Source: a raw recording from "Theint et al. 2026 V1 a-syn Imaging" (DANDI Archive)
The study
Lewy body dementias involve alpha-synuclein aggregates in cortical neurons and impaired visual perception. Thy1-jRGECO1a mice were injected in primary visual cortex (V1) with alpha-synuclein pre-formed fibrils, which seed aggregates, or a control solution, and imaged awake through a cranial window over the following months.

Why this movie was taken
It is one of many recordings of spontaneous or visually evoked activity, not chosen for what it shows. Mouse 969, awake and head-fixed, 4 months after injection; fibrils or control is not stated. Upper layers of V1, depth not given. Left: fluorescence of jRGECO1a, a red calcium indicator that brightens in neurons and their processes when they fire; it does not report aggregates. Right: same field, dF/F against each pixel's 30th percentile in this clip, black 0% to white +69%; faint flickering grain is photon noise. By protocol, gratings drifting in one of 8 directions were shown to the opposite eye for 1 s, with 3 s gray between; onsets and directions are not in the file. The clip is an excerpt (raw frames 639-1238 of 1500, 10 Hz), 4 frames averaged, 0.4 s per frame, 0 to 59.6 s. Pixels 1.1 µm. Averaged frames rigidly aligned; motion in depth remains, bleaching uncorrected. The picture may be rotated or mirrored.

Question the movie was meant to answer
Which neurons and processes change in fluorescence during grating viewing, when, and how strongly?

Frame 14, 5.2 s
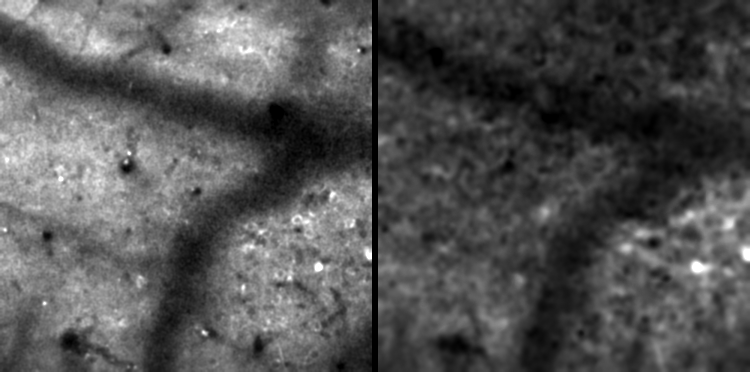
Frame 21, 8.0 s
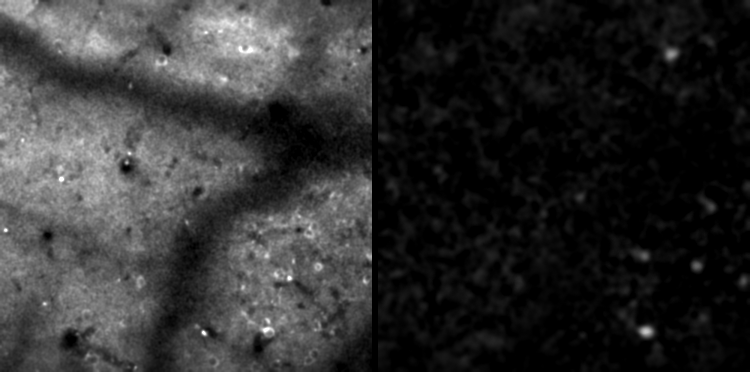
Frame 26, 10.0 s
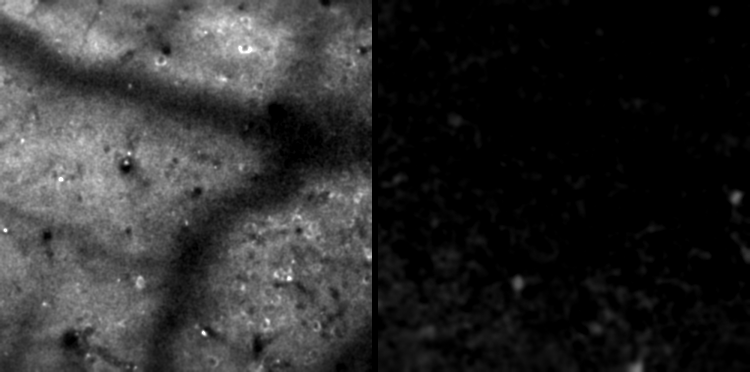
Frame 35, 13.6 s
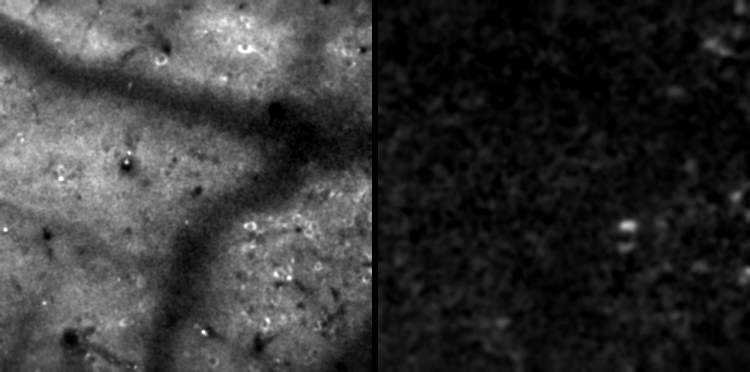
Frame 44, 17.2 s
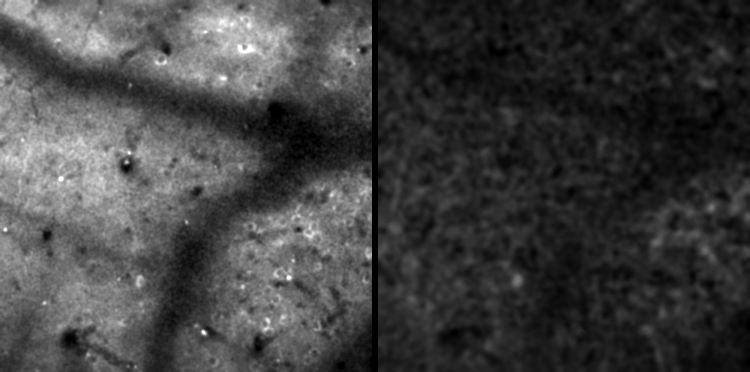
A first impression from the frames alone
Several strong events recur 32 s apart, which is eight 4 s cycles, so a repeated sequence of the 8 directions may be visible. Seen: the two broad waves peak near 5.2 and 37.2 s, exactly 32 s apart. The outer-edge neuron is bright at 9.2-9.6 and again at 41.2-41.6 s, and at 25.6 and again at 57.2-57.6 s. The upper paired patch is bright at 13.6 and visible at 45.6 s. Known: the protocol uses 8 directions and about 4 s per trial. Inference: if the order repeats, 32 s is one full set. The outer-edge neuron's 16 s steps (9.6, 25.6, 41.6, 57.6) would then fit opposite directions of one orientation in an ordered sequence. Against it: this cell also fires at 37.6 and 49.6 s, the soma across the lower branch (17.2, 25.2 s) does not recur at 49.2 or 57.2 s, both waves begin before the expected response, and I noticed the pattern after the fact in fewer than two full repeats.

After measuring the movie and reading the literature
Repeating response pattern: clear in a sister recording
Several bursts of activity in this movie do come 32 seconds apart, but they can be explained by two whole-field surges; only one of five other recordings, from the same mouse, clearly shows neurons repeating their pattern every eight gratings.

Neurons of visual cortex prefer particular directions of motion. If eight directions are shown every 4 s in a fixed order, a tuned cell should respond again after 32 s. The first reader saw several events 32 s apart and suggested this.

First, what is missing or went against it. There is no stimulus log, so the cause cannot be tested. In this movie the similarity of trials 32 s apart disappears when the field-wide strength of each trial is regressed out (z -0.6, p 0.72). It also shrinks to z 1.5 without the two surge trials, and the time window need not match the response.

The timings are mostly right. The field follows a 4.0 s rhythm, and two broad surges peak at 5.2 and 37.2 s. Three of the four named pairs have two clear members. The neuron's 57.6 s event is weak, and both the neuron and the patch fire at other times. Taken alone, p is 0.056 for the neuron and 0.12 for the patch. In favour, 26 of 168 sites favour a 32 s repeat, where 8.4 are expected. The surges differ in shape and begin before the expected response, so a change of brain state, unmeasured here, is the simplest reading.

One sister session of the same mouse is different. In rec_16236295 all six available pairs of trials eight apart are alike, 29 of 175 sites agree (8.8 expected), every half of the field shows it, period 8 beats all other periods from 2 to 11, and it survives gain regression (z 3.0). A later session is weak (3 of 7 pairs, z 0.9 after regression). Two other mice viewing gratings and one black-screen movie show nothing, although the grating mice have too few shared responses to prove a shuffled order.

So the effect is clear in 1 of 5 other movies and unproven in this one. A repeating order is likely in that session (about 75%) and even odds for the mouse. The same order across sessions is not shown: the resemblance of trials three apart in rec_16236295 is absent in the other two. The idea that 16 s steps mark opposite directions fails, since lag 4 is not raised in any of five grating movies.

Averaging and baselining cannot create a 32 s period, but the 60 s excerpt leaves only six or seven pairs. The source paper could not be opened. Fixed sequences are ordinary practice, as in PMC8397766. This is a property of the protocol and says nothing about alpha-synuclein.

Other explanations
1. Repeating direction order explains this movie too, masked by gain changes: about 30%. For: 26 of 168 sites at lag 8 and the sister session. Against: gain-regressed z -0.6.
2. Shuffled order with chance repeats. For: no effect in two other mice. Against: all six pairs in rec_16236295. About 20% for that session. The nulls in other mice are weak evidence: their cells share no trial preferences beyond independent shuffles (z -1.0, 0.3).
3. Chance spacing of surges: a given pair among 15 trials falls at lag 8 with probability 7/105 = 0.067 (arithmetic), before allowing for other lags that would also have been noticed.
4. Intrinsic rhythm near 32 s. Against: narrow peak; not in the one black-screen movie, which is another mouse. About 5%.
5. Processing. Averaging 4 frames gives 0.4 s resolution and cannot create a 32 s period. The 30th-percentile baseline is one constant per pixel and cannot either. Rigid alignment left at most 0.35 px; depth motion at the surges is not excluded. Excerpting matters most: 60 s holds 15 trials, so only 6 or 7 lag-8 pairs and fewer than two full cycles.
6. Analysis choice: measures were tried after seeing the peak; the strict 2-4 event set gives z 0.7-1.1 here.

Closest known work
PMC8397766 (opened by passages) is the nearest: two-photon imaging in awake mouse V1, 12 grating directions presented in order, 8 repeats, 2 s on and 4 s gray. Same: a repeating sequence, so tuned cells must recur once per sequence. Differs: order declared by design; other indicator; no inference of order from activity. What is left as new is only a likely fact about one unlabelled session, not biology.
PMC8643497 (opened by passages): cortical two-photon activity in an alpha-synuclein seeding model; no passage matching 'grating' or 'directions' was returned.
PMC11052719 (opened by passages): alpha-synuclein and dendritic spines in prefrontal cortex; no stimulus sequence in the passages returned.
PMC7728401 (abstract only): separates evoked from spontaneous activity in calcium imaging; relevant to the surges.

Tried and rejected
- Early trial-similarity measures: main movie lag-8 p from 0.015 to 0.37; rec_16236295 0.0005 to 0.035; rec_16236301 0.12 to 0.59 (not significant in any of these); other mice 0.23 or above.
- rec_16236301: corrected p 0.043 by events, but z 1.0 if one strong pair is dropped and 0.9 after gain regression.
- A Stouffer sum over the three sessions of mouse 969 (4.9) is not used as evidence, because the gain-regressed values are -0.6, 3.0 and 0.9.
- Opposite directions 16 s apart: lag 4 not raised in any grating movie.
- Aligning eight classes between sessions: no consistent shift.
- Lag 1 is raised in both other grating mice (z 2.8, 2.8) and here (2.6), pointing to slow state changes.
- The soma across the lower branch (17.2, 25.2 s) was not measured again.

